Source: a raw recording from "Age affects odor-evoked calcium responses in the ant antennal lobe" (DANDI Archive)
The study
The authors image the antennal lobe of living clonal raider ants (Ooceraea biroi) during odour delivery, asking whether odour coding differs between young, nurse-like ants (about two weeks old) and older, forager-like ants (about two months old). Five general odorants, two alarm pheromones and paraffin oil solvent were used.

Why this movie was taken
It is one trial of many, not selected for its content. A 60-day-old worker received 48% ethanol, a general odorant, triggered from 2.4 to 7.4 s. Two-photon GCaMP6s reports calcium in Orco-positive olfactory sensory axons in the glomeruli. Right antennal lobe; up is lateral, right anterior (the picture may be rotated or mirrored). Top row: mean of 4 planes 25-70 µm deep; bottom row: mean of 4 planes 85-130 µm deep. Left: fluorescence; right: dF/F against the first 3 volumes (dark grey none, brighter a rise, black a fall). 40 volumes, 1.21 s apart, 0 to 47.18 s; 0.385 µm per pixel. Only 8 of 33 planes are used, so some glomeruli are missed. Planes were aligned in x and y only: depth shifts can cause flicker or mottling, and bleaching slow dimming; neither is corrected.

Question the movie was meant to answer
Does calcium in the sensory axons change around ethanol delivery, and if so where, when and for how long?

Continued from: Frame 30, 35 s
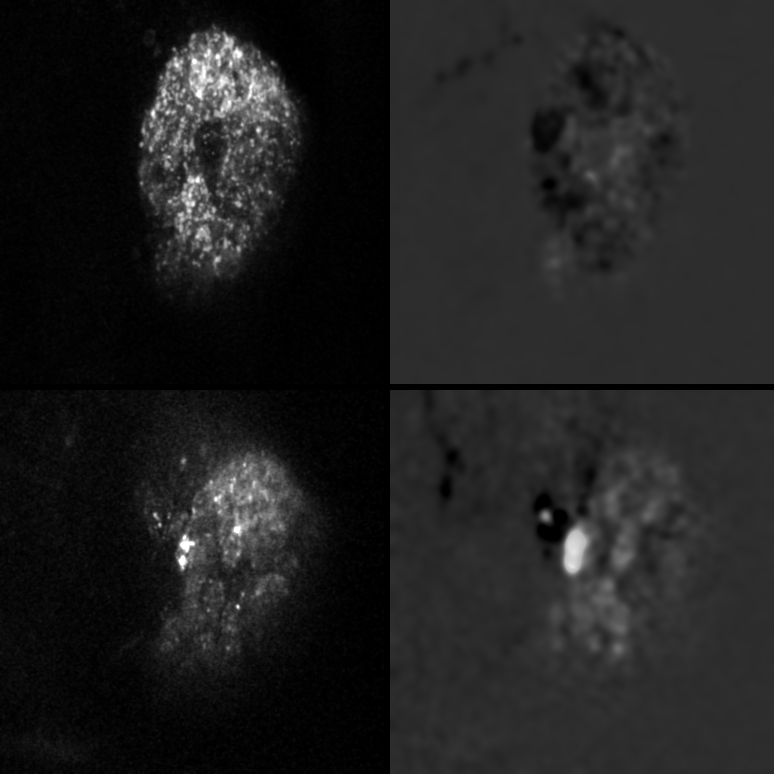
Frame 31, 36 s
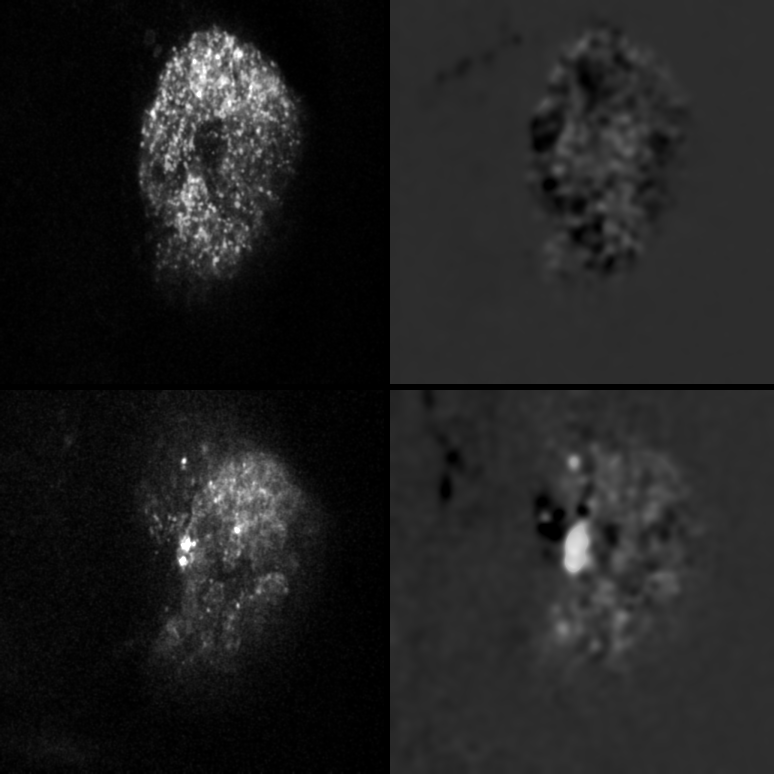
The antennal lobe moves back to its displaced position within one volume, so the return at 35 s was as brief as a pulse. The deep posterolateral spot and anteromedial patch reappear together while coarse mottling rebuilds among the superficial terminals. That speed again suggests a twitch-like pull and release, probably muscular, rather than axon firing nearly 29 s after the ethanol trigger ended.

The smooth rise across the deep terminals breaks up with the same movement. Its brightest central strip mostly fades beside a new dark spot, and the medial part splits into small patches, one newly bright toward the posterior. Much of it therefore probably depended on which axon branches lay in the planes, although the lateral terminals stay faintly raised, so a small calcium component is not excluded.

The posterior axon site widens slightly and reaches about 130%, its highest so far. It still consists of the same two bright bodies, which have stayed within about a micrometre of their starting places, so the axons there have grown brighter rather than being replaced by different ones in the picture. Calcium or a slow local shift in depth could do this. The spot inside its dark neighbour dims as the lobe moves, so that part does follow position.

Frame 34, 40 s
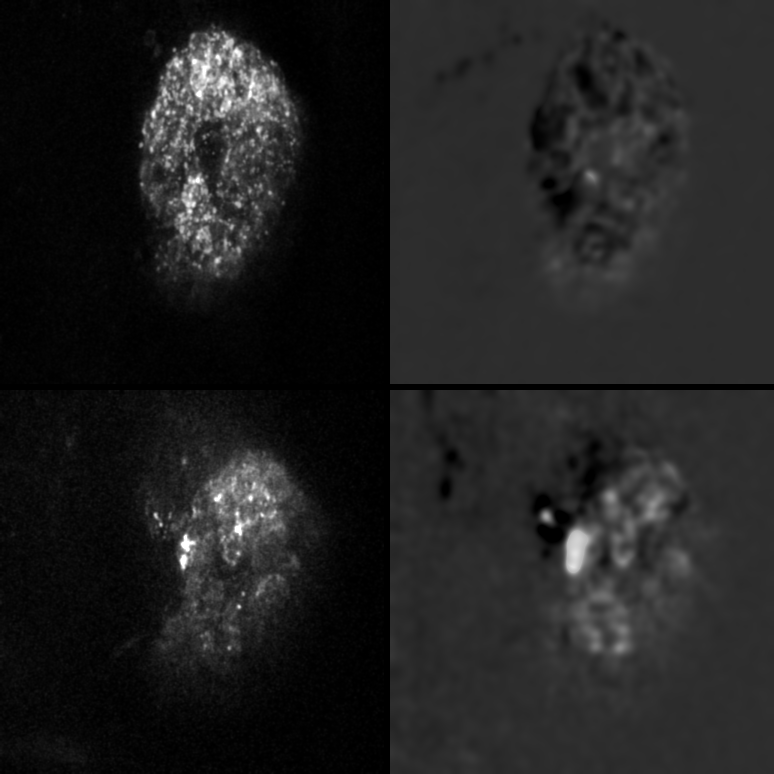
The antennal lobe holds its displaced position to 38 s, begins to relax at 39 s, and by 40 s its deep part appears to move past the starting depth. The deep anteromedial patch and posterolateral spot peak at 38 s, then fade. By 40 s the posterolateral terminals fall below baseline instead of simply returning to it, which suggests an overshoot. Superficial mottling smooths as the poorly innervated core widens back toward its starting size, much as at 21 s, but it does not exceed that size, so any overshoot shows mainly at depth.

In the deep lobe, a central U-shaped rise follows a loop of axon puncta and resembles the earlier V-shape, while medial terminals form small adjoining loops and anterolateral ones brighten. These are probably glomerular shells brought into the planes. Ethanol ended about 33 s ago, so the match with an earlier position explains them better than new firing.

The posterior axon site persists through this larger shift but narrows, and the spot inside its dark neighbour brightens again, as at 35 s. Position therefore shapes that site, although sustained calcium is not excluded.

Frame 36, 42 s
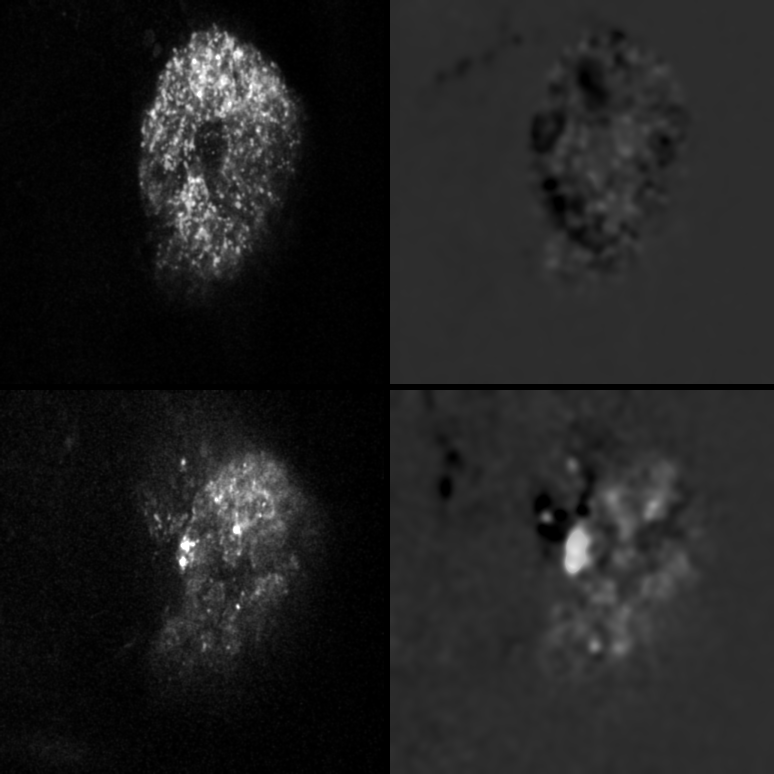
The antennal lobe appears to ease back from its overshoot over two volumes, more slowly than most of its earlier jumps. In the deep lobe, the central U-shaped rise blurs at 41 s and is mostly gone by 42 s, the medial loops break into a few small spots, and the posterolateral fall shrinks to a narrow strip. A small posterolateral axon spot brightens at 42 s over a punctum that also stands out more in the raw fluorescence, as in displaced positions. The return is partial: superficial terminals keep their posterior falls and wide, poorly innervated core. Gradual elastic recoil after a muscular pull is one possible cause.

Anteromedial deep terminals carry a broader, faint rise along an arc of axons. With ethanol off for about 34 s, a changed cross-section through their glomeruli explains this better than a response.

The posterior axon site persists and widens slightly as its puncta rearrange, while the spot in its dark neighbour dims. That spot brightened at 35 and 40 s and dimmed after each, so it probably tracks lobe position.

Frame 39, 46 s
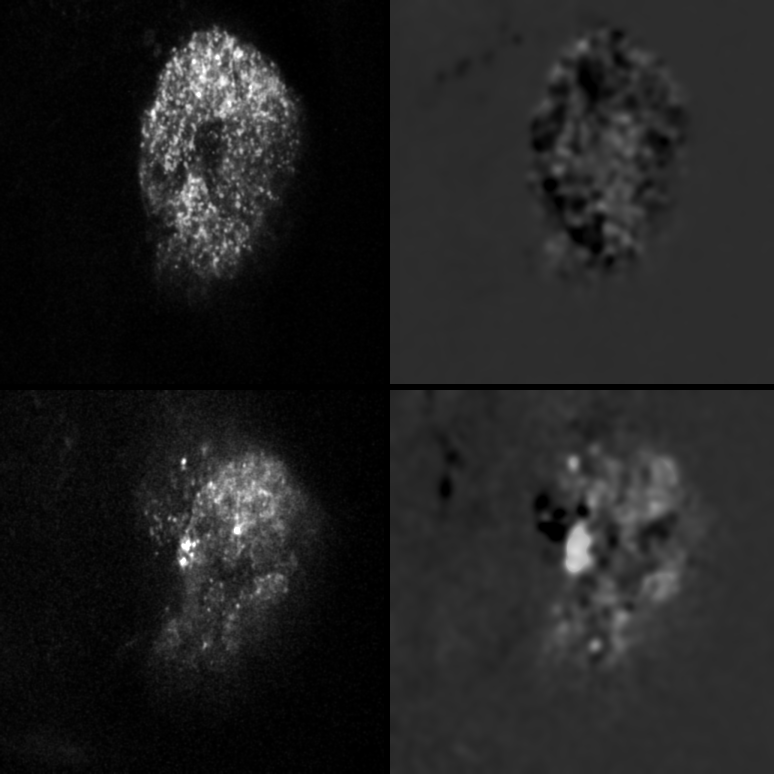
The antennal lobe dips briefly back toward its overshoot position at 44 s, then moves out to its displaced position over the next two volumes. At 44 s the small posterolateral axon spot disappears and the posterolateral fall broadens. By 45 s the spot is back and the fall has mostly cleared, and by 46 s the anteromedial terminals form a compact, glomerulus-sized patch while superficial mottling coarsens. The spot inside the posterior site's dark neighbour brightens at 44 s and is nearly gone by 46 s, which supports its tracking lobe position.

Anterolateral deep terminals rise to their highest yet, about 25%, beside a sharpening dark band. A small calcium change is possible, but the pairing again suggests a new cross-section, nearly 39 s after the ethanol trigger ended.

The posterior axon site changes little, staying at about 110%. Because GCaMP6s decays within seconds, a calcium explanation would need ongoing calcium entry or slow clearance long after the odour. A lasting local shift in depth would need no such activity, but the site's slow growth over half a minute, across all these jumps, does not prove one. No secure ethanol response has emerged in these planes.

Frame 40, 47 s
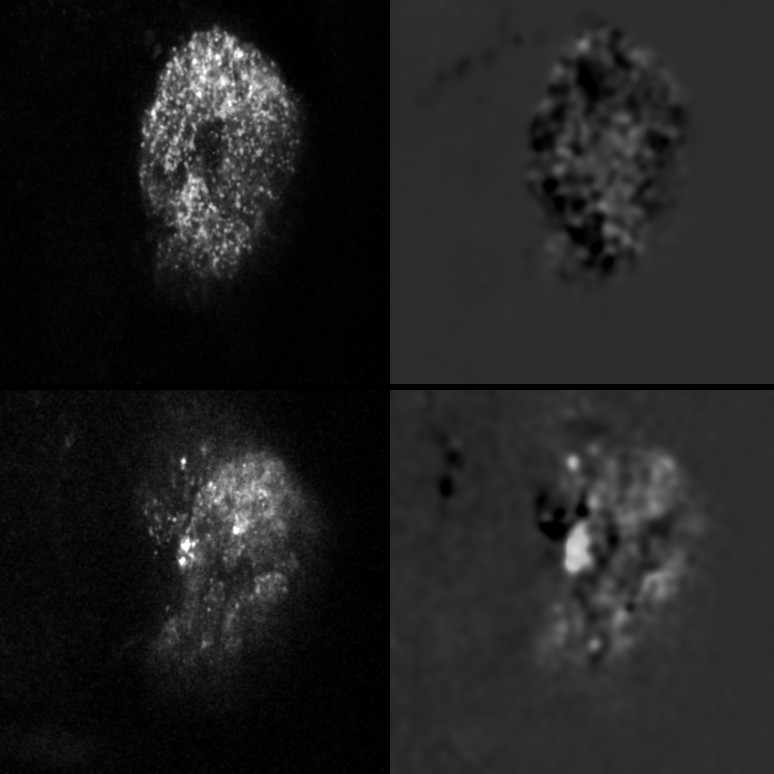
The antennal lobe stays near its displaced position as the recording ends, with only a small further adjustment in its deep part. Superficial mottling and the posterolateral axon spot barely change, while the anteromedial patch loosens into an arc that extends laterally, and the dark band beside the anterolateral terminals weakens. Faint changes also appear just outside the lobe's lateral and anterior edges, which fits slight tissue movement better than axon firing nearly 40 s after the ethanol trigger ended.

The posterior axon site persists at slightly over 100%, about a fifth below its peak near 37 s, although part of its dark neighbour fades. Its rise began during the trigger but mostly came afterwards, and it never returns to baseline, so the movie gives no end to a possible calcium response there. Its slow time course is unlike a brief odour response; sustained calcium and a lasting local shift in depth remain unresolved.

Ethanol therefore evokes no secure response in these planes. A weak response could be hidden by the movement, and responding glomeruli could lie in the 25 unused planes, so this trial does not show that the axons ignored ethanol.

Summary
Olfactory neurons in the ant's antenna convert odour into spikes through receptor-Orco channels, and calcium then enters their terminals in the antennal lobe, where GCaMP6s reports it. In this trial, tissue movement probably dominates that report. The axons are nearly flat at 0-2 s, and weak deep changes appear from about 4 s, during ethanol. By 10 s, anteromedial and posterolateral patches are clear, but bright puncta are rearranged with them. These patches then fade and return repeatedly as the lobe appears to shift in depth. It moves toward its starting depth near 13, 19-21, 25, 31 and 35 s, its deep part probably overshoots at 40 s, and the displaced pattern returns between these moves. Superficial terminals alternate between coarse mottling and smoother patterns, and the two depths do not always move together. One deep posterior axon site behaves differently: it begins brightening during ethanol, reaches about 20% at the trigger's end, 60% at 13 s, 100% at 18 s and 130% near 37 s, and is still slightly over 100% at 47 s.

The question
The movie answers only partly. No secure, time-limited calcium response to ethanol appears at either depth. In another 60-day-old ant's ethanol trial from this dataset, two superficial glomeruli rise from about 5 s, reach 40-50% by 7-8 s and fade over the following seconds; no superficial site here does that. The 5 and 8 s frames show only weak candidates. The anteromedial patch holds slightly over 20% from 6 to 8 s, but it rises again at 10 s, vanishes within one volume at 13 s, and returns at 36 s and, more loosely, at 47 s, long after ethanol, while puncta rearrange, so displacement explains it better. The posterior site (10, 21, 36 and 47 s) starts near the trigger, but most of its rise follows the trigger's end and it never returns to baseline, so its duration cannot be given. In this ant's other ethanol trial the matching posterior, anteromedial and posteromedial sites show no comparable rise, which argues against a repeatable response, though the planes may not match exactly in depth. Movement could hide a weak response, 25 planes are unused, and without a solvent comparison this trial cannot establish that ethanol is ineffective.

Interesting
1. The lobe shifts abruptly, often 4-6 s apart. This could reflect gut or head muscle contraction, or haemolymph pumping. I am fairly confident of movement but not of its cause. Faster imaging of a calcium-independent marker, with muscle recording, would test it.

2. The posterior axon site more than doubles its brightness over about half a minute, in the same two puncta, and does not follow the whole-lobe shifts. Its dark neighbour stops darkening by about 8-10 s, before most of the rise, so the two are not simply exchanging places. Sustained calcium, perhaps in spontaneously active or stressed axons, and a slow local shift in depth both remain open; I have low confidence in either. Three-dimensional registration of all planes, a calcium-independent marker and repeated ethanol and solvent trials would separate these.

3. Deep puncta form loops near 21 and 40 s, probably glomerular shells entering the planes. This suggests that sensory terminals favour glomerular rims, as in honeybees [PMC4148592], and that a shifted shell can mimic activation. Confidence is low to moderate, because averaging four planes could merge neighbouring structures. Single-plane stacks with synaptic and projection-neuron labels would test it.

